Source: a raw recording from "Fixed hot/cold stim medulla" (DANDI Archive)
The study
The authors image live larval zebrafish while the water flowing past them is warmed and cooled, to ask how neurons of the medulla represent hot and cold stimuli.

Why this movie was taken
It is one of many recordings; hindbrain planes were imaged one after another, each during its own run of the same temperature sequence. This is plane index 8 of fish 95 (6 days post fertilisation, nac -/-; Elavl3-H2B:GCaMP6s), aimed at the medulla; neighbouring regions may be in the field. The indicator sits in neuronal nuclei: each small spot is a nucleus, brighter when its neuron is active. One grey panel, 0-1068 s, 171 frames, each a 6.3 s average of 15 raw frames, so faster changes are blurred. Pixels are 0.893 µm (field about 400 µm). Water starts near 24.7 °C; main cooling at 31-79, 318-415, 732-810 and 867-924 s; main warming at 79-104, 138-162, 196-218, 497-544, 621-653 and 972-1013 s; range about 18-34 °C. Images are smoothed, with fixed contrast and no motion or bleaching correction; the focal plane can drift, fine speckle is photon noise, and the picture may be rotated or mirrored. It was not chosen for its content and may be uneventful.

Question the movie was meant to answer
Does nuclear calcium fluorescence in this plane change with water temperature and, if so, where and when?

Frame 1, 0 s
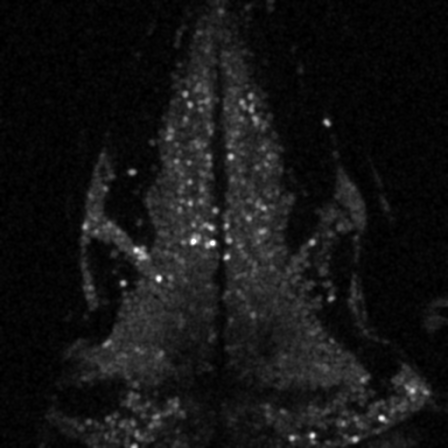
We are looking at the hindbrain of a living larval zebrafish, its two halves mirrored across a dark, nucleus-poor midline. The medulla tapers, probably caudally toward the spinal cord. The broad end is probably rostral, and the nucleus-rich band beyond it may be cerebellum or midbrain. The flanking strands and scattered cells are probably cranial ganglia or tissue around the ears.

When a neuron fires, calcium enters its cytoplasm and spreads into the nucleus, where GCaMP6s brightens and then fades over seconds. The signal is therefore a slow, smoothed trace of spiking. In other larval zebrafish work, trigeminal and other somatosensory neurons carry temperature into the hindbrain, where different cells follow the temperature itself, its rate of change, or the swimming it triggers. Repeated cooling and warming should help separate these.

The water is still near 24.7 °C, so this is the baseline. Most nuclei are dim, while a sparse minority is bright, including a paramedian group in mid-medulla that is stronger on one side and smaller groups in both halves of the tapering medulla. These could be spontaneously active neurons, but high indicator expression would look the same in a single frame. Only changes timed to the stimulus, starting with cooling at 31 s, can link any of them to temperature.

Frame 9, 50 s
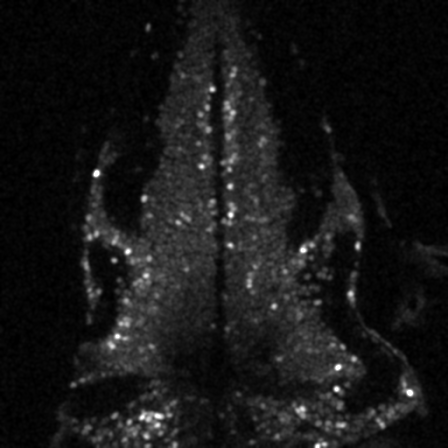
The plane has slid to a different depth of the hindbrain, so most of the change here is a change of which neurons we sample, not a response to cold. Between 6 and 25 s, before cooling begins, the mid-medulla paramedian group and the scattered caudal bright nuclei give way to rows of bright nuclei flanking the midline. Non-neural outlines shift too: a thin strand joins the lateral tissue and new structure appears beside the head, which calcium cannot explain. The mounted fish or the focus probably settled.

From 31 s, as the water cools, the plane is steadier. A few nuclei brighten by 44-50 s, on both sides where the lateral strands meet the hindbrain and along one lateral margin of the rostral hindbrain. These could be cold-driven cells, but some marginal ones were already bright at 31 s, and residual drift is possible. The 0 s frame therefore no longer serves as their baseline; 25-31 s is better, and later coolings must repeat the effect.

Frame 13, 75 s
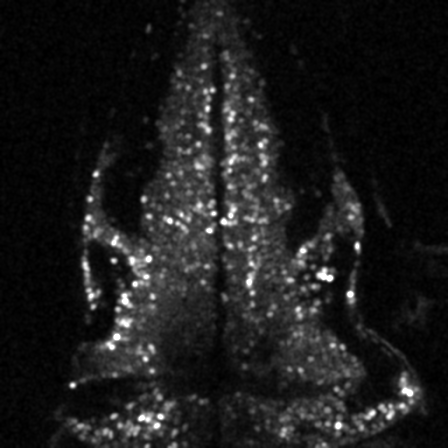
As the water nears the end of its first cooling, the medulla recruits many more neurons, in two phases. From about 57 to 69 s, nuclei build up gradually where the lateral strands meet the hindbrain, in a transverse band across mid-medulla, and in a compact cluster on one flank, possibly a cranial ganglion. By 75 s nuclei light up throughout both halves of the tapering medulla, while the rostral core near the midline stays largely dim.

Most landmarks and already bright nuclei hold their places, so calcium rise explains this better than the early plane shift. The tissue beside the head fades, however, so some slippage in depth may contribute, and could explain two rostral marginal nuclei that vanish. Cold could also alter the indicator itself, but that should not pick out regions.

The early group may carry thermosensory input. The later, broad step could be neurons with a colder threshold, or swimming or arousal; rewarming at 79 s will help show whether it tracks cold.

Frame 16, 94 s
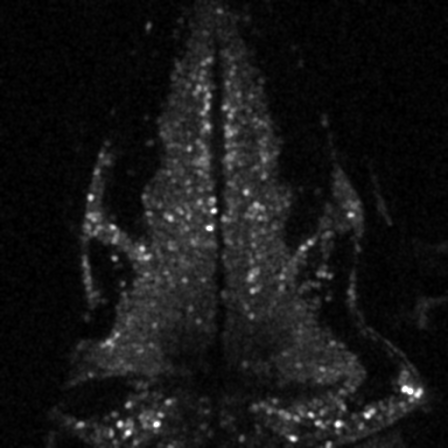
The medulla's cold-period activity is collapsing as the water rewarms, which ties it more closely to temperature. Nuclei along the rostral lateral margin and in the presumed ganglion are weakening by 82 s, while much of the medulla stays bright. By 88 s the margin has nearly gone quiet, and by 94 s nuclei have dimmed through both halves of the medulla and in the lateral strands.

Nuclear GCaMP6s clears slowly, so this graded fade probably means that firing dropped near the end of cooling or early in warming. That fits neurons driven by cold or by falling temperature, but a single bout of swimming or arousal would decay similarly.

Two nuclei beside the midline stay bright, so the dimming is not uniform. A few others stand out more in mid-medulla and the rostral core, but no broad warm-activated population appears. The rostral band also changes shape, so depth drift may explain some gains and losses, especially at the margin.

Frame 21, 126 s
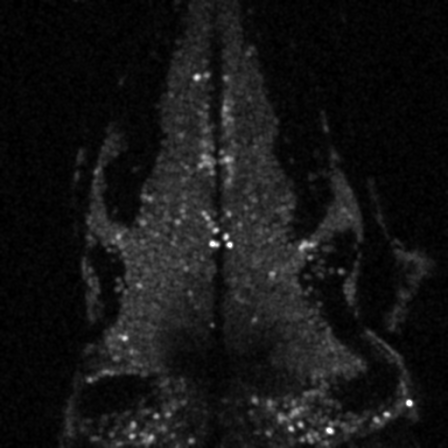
The medulla has largely returned to a quiet state after the first cooling. By 101 s, as warming ends, most scattered nuclei in both halves and along the lateral strands have dimmed while the hindbrain outline barely moves, so this step is best read as calcium clearing after firing dropped. The remaining rows beside the midline thin out more slowly.

From about 107 s a different set stands out: a tight group straddling the midline in mid-medulla, a more caudal paramedian pair of clusters, and a few nuclei where one lateral strand meets the hindbrain. They could be warm- or rewarming-activated neurons, but the tissue beside the head re-emerges and the lateral strands and rostral band change shape over the same period, so much of this probably reflects a new depth.

The water is back near its starting 24.8 °C, yet the plane matches neither 0 s nor 31 s, so depth does not simply follow temperature. It moved one way while the water cooled and the other way once it warmed, as if it follows the direction of change. The broad cold recruitment survives this: the depth around 75-94 s was also sampled at about 12 s, in water near 24.7 °C, when most of those nuclei were dim.

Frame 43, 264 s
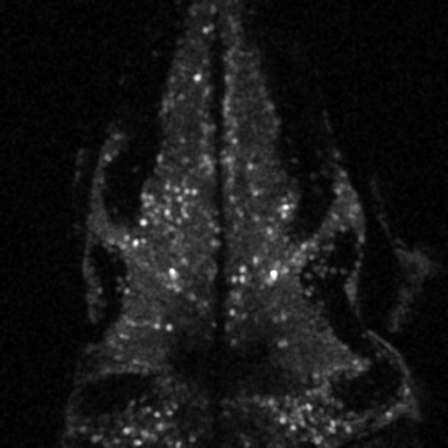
After the successive warmings, the medulla settles into a sustained, patterned active state, the first good candidate for a heat-linked population. At 151 s, during the second warming, both halves brighten broadly; smeared nuclei suggest the fish also moved, perhaps while swimming. This glow is gone by 170 s, when paired marginal nuclei and short oblique rows stand out, but the strands and the tissue beside the head have shifted, so that set may partly reflect depth.

By 220 s, just after the third warming, many nuclei are lit across the lateral mid-medulla, more on one side, with others caudally. Much of the mid-medullary pattern persists to 264 s, too long for clearance after one brief burst, so these cells probably keep firing, perhaps because the water is still hot.

Outlines and one caudal nucleus again match 126 s, making depth a weaker explanation. The paramedian group's loss after 151 s, despite that match, suggests its earlier brightness was at least partly activity rather than mainly depth, as I had proposed. Cooling at 318 s will test heat dependence.

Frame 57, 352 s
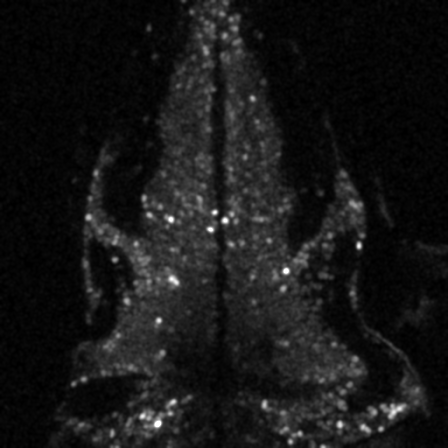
The medulla's candidate heat-linked population goes quiet across the start of the second cooling, which supports its link to warmth but does not settle it. The lateral mid-medullary nuclei stay lit through 308 s. The rostral paramedian nuclei fade by 295 s and flare for about one frame at 308 s along with much of the mid-medulla, so some of this activity comes in episodes, perhaps swimming or arousal, and is less steady than I suggested.

By 320 s the paramedian set has faded and the lateral group has weakened while the outlines hold. That is real calcium clearance, but too close to cooling onset at 318 s to be attributed to cold alone. The lateral group keeps shrinking by 339 s. A row of cells at one mid-medullary margin persists, flares briefly at 345 s, and dims again by 352 s.

Three nuclei close beside the mid-medullary midline brighten from about 333 s and are strong by 345-352 s, and the caudal tip is brighter. The water has cooled only to about 27-28 °C, still above its starting value, so if these are cooling responses they need a fall in temperature rather than absolute cold. The tissue beside the head has faded again, as in the first cooling, so a depth shift that accompanies cooling could also contribute.

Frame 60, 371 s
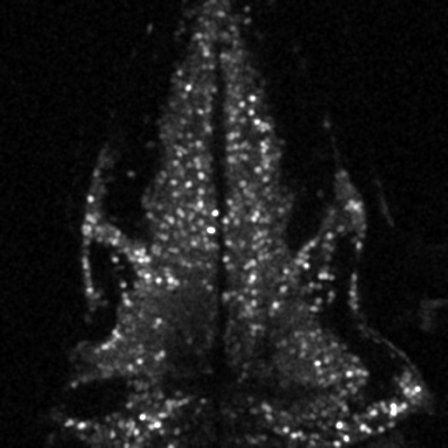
Well into the second cooling, the medulla again recruits neurons in both halves, repeating its first cold response. Nuclei emerge faintly at 358 s, sharpen by 364 s and are brightest at 371 s, through the tapering medulla, where the lateral strands meet it and in the presumed ganglion on one flank. Much of the rostral core again stays dim. Although the water starts from about 32 °C, the broad step again comes 40-53 s after cooling began, against about 44 s the first time.

The water is now at about 26.6-24.7 °C, at or above the starting temperature at which most of these nuclei were dim, whereas the first response came near 19-21 °C. An absolute cold threshold therefore cannot explain both. Both coolings are fast, about 0.12-0.14 °C per second, so neurons sensitive to falling temperature, or to cold relative to recent warmth, fit better. Slow nuclear calcium adds lag, and swimming or arousal evoked by cooling could contribute.

Depth is still moving, but the plane at 371 s closely matches that at 6 s, when the same nuclei were about half as bright, so calcium is the likelier cause for most of them. Some mid-medullary marginal nuclei may have left the plane. The three midline cells first seen at 345-352 s stay bright, two of them strongly.

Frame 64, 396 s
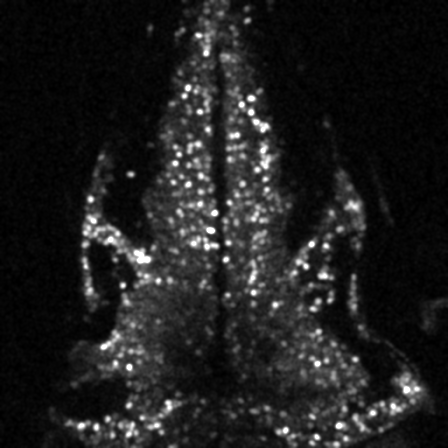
As cooling continues, medullary activity becomes stronger and spreads to somewhat more neurons, rather than fading as it would after a single swim or brief arousal. Many nuclei in both halves of the tapering medulla brighten in place from 377 s onward, and moderately and strongly lit nuclei both increase. A compact group beside the mid-medullary midline emerges at 377 s and is clear by 383 s, and cells where one lateral strand meets the hindbrain keep brightening to 396 s. The broad response had therefore not peaked at 371 s. Sustained or repeated firing seems likely, driven by cold or by continued cooling, since both persist here as the water falls from about 25 to 21 °C.

The recruitment is not uniform. A few rostrolateral mid-medullary nuclei dim, perhaps because they respond transiently or adapt, while the hindbrain's rostral margins gain lit cells and a few more appear in the rostral core. Outlines are nearly constant over this interval, so most of the gain is calcium, although an isolated cell outside the brain also brightens and some depth change remains. The midline nuclei first seen at 345-352 s stay bright. What the cells do once the water stops cooling should help distinguish dependence on absolute cold from dependence on falling temperature.

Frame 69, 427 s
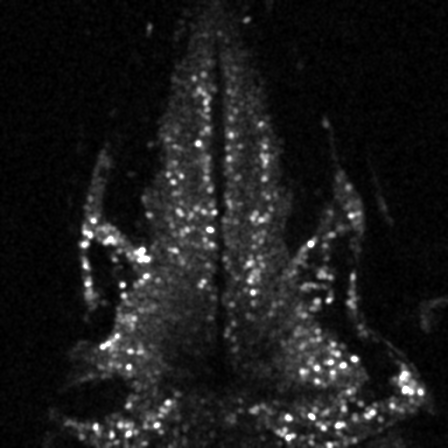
The medulla's cold-period activity collapses around the end of cooling, without waiting for the water to rewarm. Activity across the hindbrain peaks near 402 s, when the water is still falling past 20 °C. Many nuclei in both halves of the tapering medulla weaken by 408 s, and the fade continues to 427 s, most completely toward the caudal tip. Cooling ends at 415 s and the water then holds near 18.3 °C, so these cells fade in the coldest water of the cycle. Their early decline fits neurons that signal falling temperature, or adapt, better than a steady readout of cold.

Not all cells follow: nuclei where one lateral strand meets the hindbrain are brighter at 427 s than at 396 s, and one of the two midline nuclei stays bright while the other weakens. Cold-recruited neurons therefore seem to include a transient and a more sustained set. A group at one rostrolateral margin also builds up from about 395 s, while cooling is still under way, and is strongest from 408 to 427 s; late cold or a motor episode could recruit it. Outlines hold, favouring calcium, but the isolated cell outside the brain also fades and the rostral band changes, so some depth drift is likely.

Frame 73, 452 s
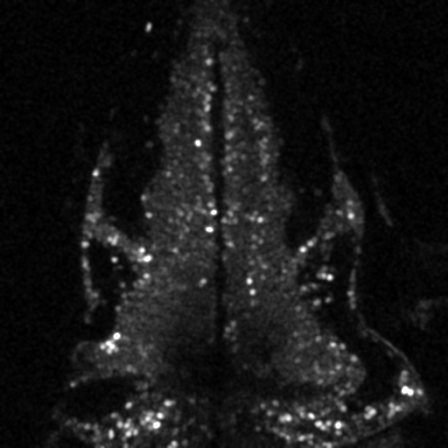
The medulla settles into a quieter state after the second cooling, although the water stays near 18.3 °C throughout. Nuclei in both halves keep fading, most by 446 s, leaving a few bright cells beside the midline. Even the strand-junction cells that outlasted cooling lose about half their brightness between 427 and 452 s. Cold alone therefore does not hold most of these neurons at full activity, which supports adaptation or sensitivity to falling temperature, though the slow tail partly reflects calcium clearance.

The rostrolateral group that lit up late in cooling was also transient: most of its nuclei dim by 433-440 s and its strongest marginal cell by 446 s.

Against this decline, a small cluster at the opposite rostrolateral margin brightens a little, as do one midline nucleus and a strand nucleus near its hindbrain junction. Outlines mostly hold to about 446 s, but the isolated outside cell brightens and the rostral band changes, so drift may contribute.

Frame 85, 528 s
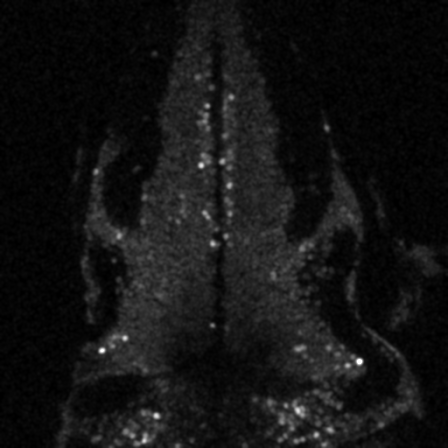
The medulla passes through two states: neurons beside the midline become more active in steady cold, then most of the plane goes quiet as the water warms. From 465 to 490 s, at about 18.2 °C, nuclei brighten in rows along both sides of the midline while the strand-junction cells go on fading, so the hindbrain is not simply quieting. Depth changes too, and the two earlier midline nuclei fade as new neighbours appear. But similar depths were sampled before, and the same nuclei were about half as bright at 37-50 s, in water at about 24-22 °C, and about a fifth as bright at 333-339 s, near 29-30 °C. That graded difference suggests tonic cold cells rather than a depth effect.

Most of these nuclei are still lit at 503 s, just after warming starts at 497 s. They fade by 515 s, with the water still near 21 °C, and fall to about half by 528 s, and nuclei where the strands join the hindbrain also go dark. Depth is nearly constant to about 515 s, so the first part of this loss fits cold-driven firing switched off by warming. After that the tissue beside the head re-emerges and the isolated outside cell fades, so depth drift contributes.

The heat-linked lateral mid-medullary group has not returned; warming alone may not suffice. Only a few nuclei at one rostrolateral margin brighten.

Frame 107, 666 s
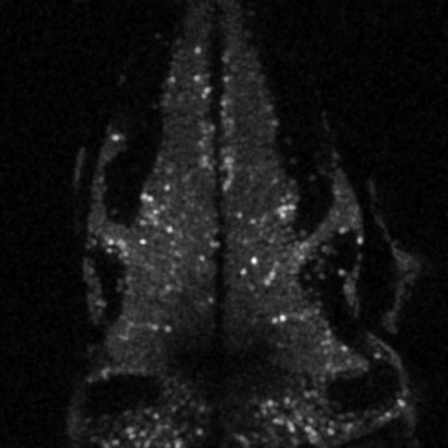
The medulla's heat-linked lateral neurons return with the second warming of this cycle, as if they need enough heat rather than warming alone. After the first warming ends at 544 s, with the water holding near 25 °C, only a few marginal mid-medullary nuclei on each side and the paramedian caudal rows stand out at 553 s. Scattered mid-medullary nuclei join by 572 s but largely fade by 597 s.

At 622 s, as warming resumes, the plane is still fairly quiet. By 641 s, near 29 °C, many lateral nuclei brighten on both sides. Midline neighbours and outlines match 622 s, so this step is best explained by calcium. Some of these cells dim again within one frame, but lateral activity persists at 666 s, after the main warming stops near 31 °C, fitting cells that follow hot water, although swimming or arousal is possible.

The tissue beside the head looks alike at 528 and 622 s but differs at 553 and 666 s, so focus probably shifts around each warming and relaxes while the water holds steady. The swap in bright cells from 641 to 666 s may therefore be depth.

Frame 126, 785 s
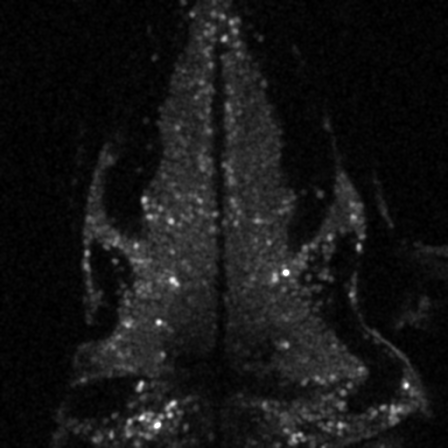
The medulla's heat-linked lateral neurons stay active long after warming ends at 653 s, while the water holds at about 31-32 °C, then fade during the third cooling, as they did around the second. This fits cells that follow warm water rather than its rate of change. Their activity is not steady: it thins at 685 s, returns on both sides at 704 s, and remains strong on one side at 748 s, 16 s into cooling, before shrinking by 766 s and further by 785 s. Nuclear calcium lag could explain part of that delay. Paired rostral clusters also brighten from 685 to 748 s, then weaken, possibly reflecting motor or arousal activity.

At 53 s into cooling, the broad cold recruitment seen twice before has not reappeared; only nuclei at the caudal tip brighten clearly. This weakens a fixed delay from cooling onset. The water is still about 27.5 °C, slightly warmer than when the second response began, and it is cooling more slowly than before, about 0.09 °C per second, so either a need for colder water or a need for faster cooling could explain the silence. The tip's midline closes and the tissue beside the head largely disappears, so depth drift probably contributes to both the tip's gain and the lateral loss.

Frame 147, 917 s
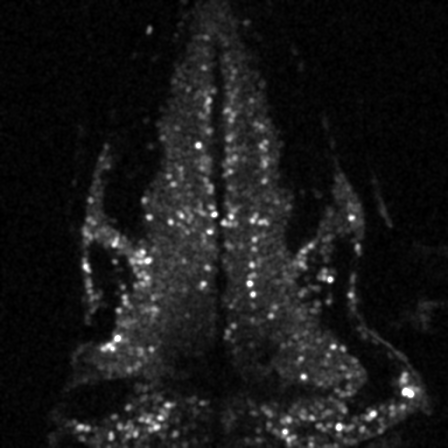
The medulla produces its third broad cold response, but only during the second stage of cooling. Near the end of the first stage, at 804 s, a few midline nuclei, a strand-junction cluster and a short rostral row light up; the cluster and row persist to 829 s but are dim by 854 s, during the pause near 25 °C, while midline cells stay lit. Adaptation or sensitivity to falling temperature could explain that fade, but the plane is also drifting away from its end-of-cooling depth.

Activity is still sparse at 892 s. By 917 s, near 19 °C, nuclei brighten across mid-medulla, along both lateral margins, at one strand junction, and in a column parallel to the midline, clearer on one side. Depth moves over this step, but it returns to where it was at 804-829 s, when many of these nuclei were less than half as bright in water near 25 °C. Calcium therefore explains most of the gain.

A simple cold threshold does not explain the late onset, because in the second cooling the broad response was already strong at 25 °C. The first stage here was the slowest cooling so far, about 0.09 °C per second against 0.11-0.14 in the three coolings that recruited neurons, so sensitivity to the rate of cooling, perhaps combined with cold, fits better. Swimming or arousal could also recruit the column.

The caudal tip fades as cooling proceeds, so its gain at 785 s was probably not a sustained cold response; the isolated outside cell's appearance suggests depth drift contributes.

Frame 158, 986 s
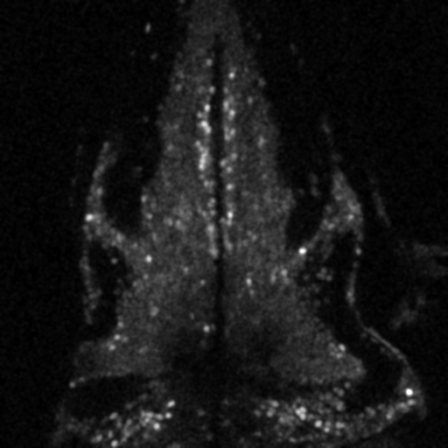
The medulla holds part of its cold response after cooling ends, then loses most of it once the water warms. The broad recruitment is strongest around 930 s, just after cooling stops at 924 s. Scattered nuclei in the tapering medulla weaken by 955-961 s, as falling-temperature or adapting cells might, but the strand-junction cluster, the transverse mid-medullary band and the paramedian column persist, gradually dimming, to 974 s. The water holds near 18.3 °C, outlines change only slowly, and 50 s is long for clearance alone, so these cells probably keep firing in cold water. Falling temperature therefore does not account for all cold-recruited cells.

By 986 s, 14 s into warming and at about 22 °C, the cluster is down to about one bright nucleus and the column has nearly gone, fitting tonic cold cells switching off. The rows close beside the midline stand out because they survive: they were already lit in the cold at 955-980 s, as similar rows were at 465-503 s. Their persistence for the first seconds of warming repeats what those rows did at 503 s and argues against a new warm response. However, nuclei look smeared and the rostral band and tissue beside the head change, so movement or depth shift probably accounts for part of the abrupt loss elsewhere.

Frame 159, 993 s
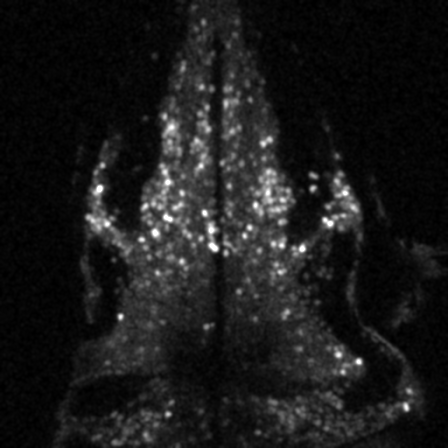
The medulla switches on a large, two-sided population within about 6 s, 21 s into the last warming. Dense groups in both lateral halves of mid-medulla light up, along with a lateral column further caudally, nuclei in both lateral strands (probably ganglia), and a short group beside the midline. The rostral core stays dim. Faint nuclei between one strand and the medulla brighten in place. The plane is sliding meanwhile, but it passes through a depth sampled before, at 320-326 and 515-521 s, when most of this population was dim, so a calcium rise explains most of this.

The heat-linked lateral region is active again, but the water is only about 23.5 °C, still cooler than at the start, so this is not a response to absolute heat. Rapidly rising temperature is possible. The abrupt, widespread onset, just after the blurred nuclei of 986 s, suits a swimming or struggling episode better, with the strand nuclei perhaps reporting sensory input. The two-sided glow at 151 s, which also came with smeared nuclei during a warming, looks like a weaker relative.

The rostral band dims and the caudal midline rows change, so depth or movement still contributes. The dark clusters at 986 s are therefore weaker evidence that warming switched cold cells off.

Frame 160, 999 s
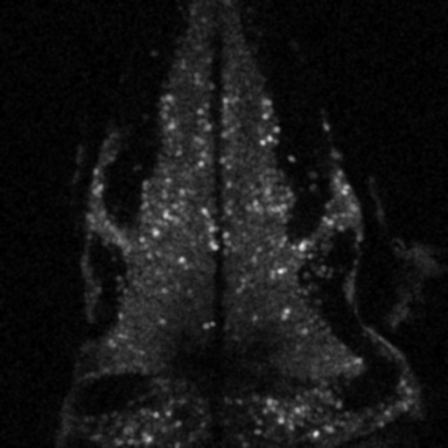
The medulla's two-sided burst subsides within one 6 s frame, although the main warming continues to 1013 s. Dense lateral mid-medullary groups, the caudal lateral column and both lateral strands dim together, to about half. Many of the same nuclei, including the short group beside the midline, remain recognisable in place but weaker, so falling calcium probably explains much of this. The synchronous rise and fall suggest a brief swim or struggle, or a phasic thermal response that adapts quickly. Steady coding of temperature or of its rise fits poorly.

The shutdown is incomplete: mid-medullary nuclei remain moderately bright, perhaps from residual calcium or continued firing. A small group at one caudal lateral margin now stands out, with a weaker counterpart opposite, and could be late warm-responsive cells. However, the rostral band regains bright nuclei, cells beside one strand become clearer and the plane keeps sliding, so a depth shift probably contributes to both gains and losses.

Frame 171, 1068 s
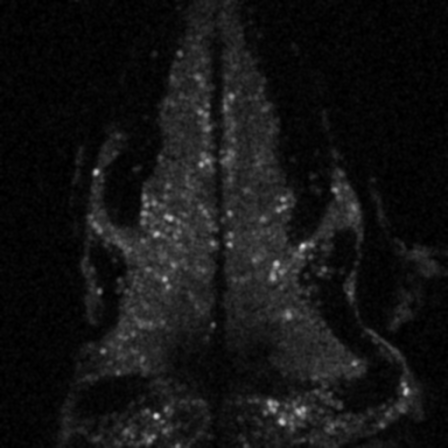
The hindbrain slides out of the sampled depth as the last warming ends, then returns, so the intermediate nuclei cannot be read as a response replacing the burst. By 1011 s the strands and tissue beside the head change shape, and caudal clusters beside the midline replace the lateral mid-medullary pattern until at least 1043 s, while the water cools from about 28.5 to 25-26 °C.

A rostral-band row comes up mostly while the plane is still sliding, so it may be depth. Once the plane holds, oblique lateral rows emerge on one side by 1024 s, and a cluster at one rostrolateral margin flares around 1049 s; these are probably real activity after heating, whether thermal or motor.

Near-original outlines return by 1062-1068 s. Compared with 999 s, the strands are dimmer and the caudal lateral groups nearly gone, but lateral mid-medullary nuclei are lit on both sides at 1068 s, more clearly than a frame earlier. The water has been warming again since 1052 s and is close to 29-30 °C, so this is better read as a fresh response to heat than as firing that outlasted the previous warming.

Overall, repeated lateral warm activity and broader cold recruitment support temperature-linked responses here, but swimming and depth shifts leave individual cells' tuning unresolved.

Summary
In this larval hindbrain, neurons are recruited in different patterns as the water cools and warms, and nuclear GCaMP6s reports their firing slowly. During cooling, nuclei brighten in both halves of the medulla, where the lateral strands join it, and in a presumed cranial ganglion (57-75, 358-402 and 905-930 s). A fixed cold threshold does not explain this: the second response began near 26-27 °C, the others at about 21-22 °C, and the slowest cooling (732-810 s, about 0.09 °C per second) recruited few cells even at 25 °C. Sensitivity to how fast the water cools, combined with cold, fits better. Many cells fade around the end of cooling although the water stays near 18 °C. Strand-junction cells outlast it, and rows beside the midline stay lit until after warming begins (497 and 972 s).

In hot water, lateral mid-medullary nuclei stay lit for long periods (220-308 and 641-748 s, at about 29-34 °C), with episodic fluctuations, and light again at 1068 s as the water is rewarmed. They weaken as cooling begins or proceeds. A brief two-sided burst at 993 s, in water at only 23.5 °C, looks more like movement. Trigeminal and other sensory input probably drives some of this. Swimming, arousal and repeated depth shifts are mixed in.

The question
Yes for populations, not yet for single cells. Broad cold recruitment appears in all three cycles. The plane reaches nearly the same depth at 817 s, in water at 25 °C, as at 427 and 930 s in cold water, and nuclei bright in the cold frames are then less than half as bright. Lateral mid-medullary nuclei lit at 282-308 s (32 °C) are about a third as bright at 521 and 622 s (22-25 °C), at similar depth. Rows beside the midline are bright at 484-503 s (18-19 °C), about half as bright at 37-50 s (22-24 °C) and a fifth at 333-339 s (29-30 °C). These comparisons argue that calcium, not focus, carries much of the temperature signal. Other warm and cold frames sample different depths, and behaviour is unrecorded, so individual tuning remains unresolved.

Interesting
1. Strand and presumed ganglion nuclei brighten with the medullary cold response (clear at 427 and 917-930 s). They could be sensory neurons supplying cold input. Moderate confidence in their activity, low in their identity. Test with anatomical registration, sensory-neuron markers and ablation during cooling.

2. The 993 s burst spans both lateral medullary halves and strands, then halves by 999 s, and follows a frame with blurred nuclei. In another recording of the same fish, similar blurred bursts appear both near 1000 s and around 620 s, in steady 25 °C water before warming started. A swim or struggle, sometimes provoked by warming, is therefore likelier than a phasic thermal response. Good confidence that calcium rose, moderate in the cause. Test with unaveraged frames, tail or motor-nerve recording, and paralysis.

3. The imaged depth follows the recent direction of temperature change rather than temperature: it moves one way during cooling, the other during warming, and relaxes within a minute or two while the water holds steady. Other planes of this fish and a second fish show the same pattern, so the apparatus is a likelier cause than this fish's muscle tone; heating a water-immersion objective is known to change its working distance by about 11 µm [PMC6707784]. High confidence in the shift, moderate in the mechanism. It could masquerade as opposing warming and cooling populations. Test with volumetric imaging, a calcium-insensitive nuclear marker, and beads in agarose without a fish.

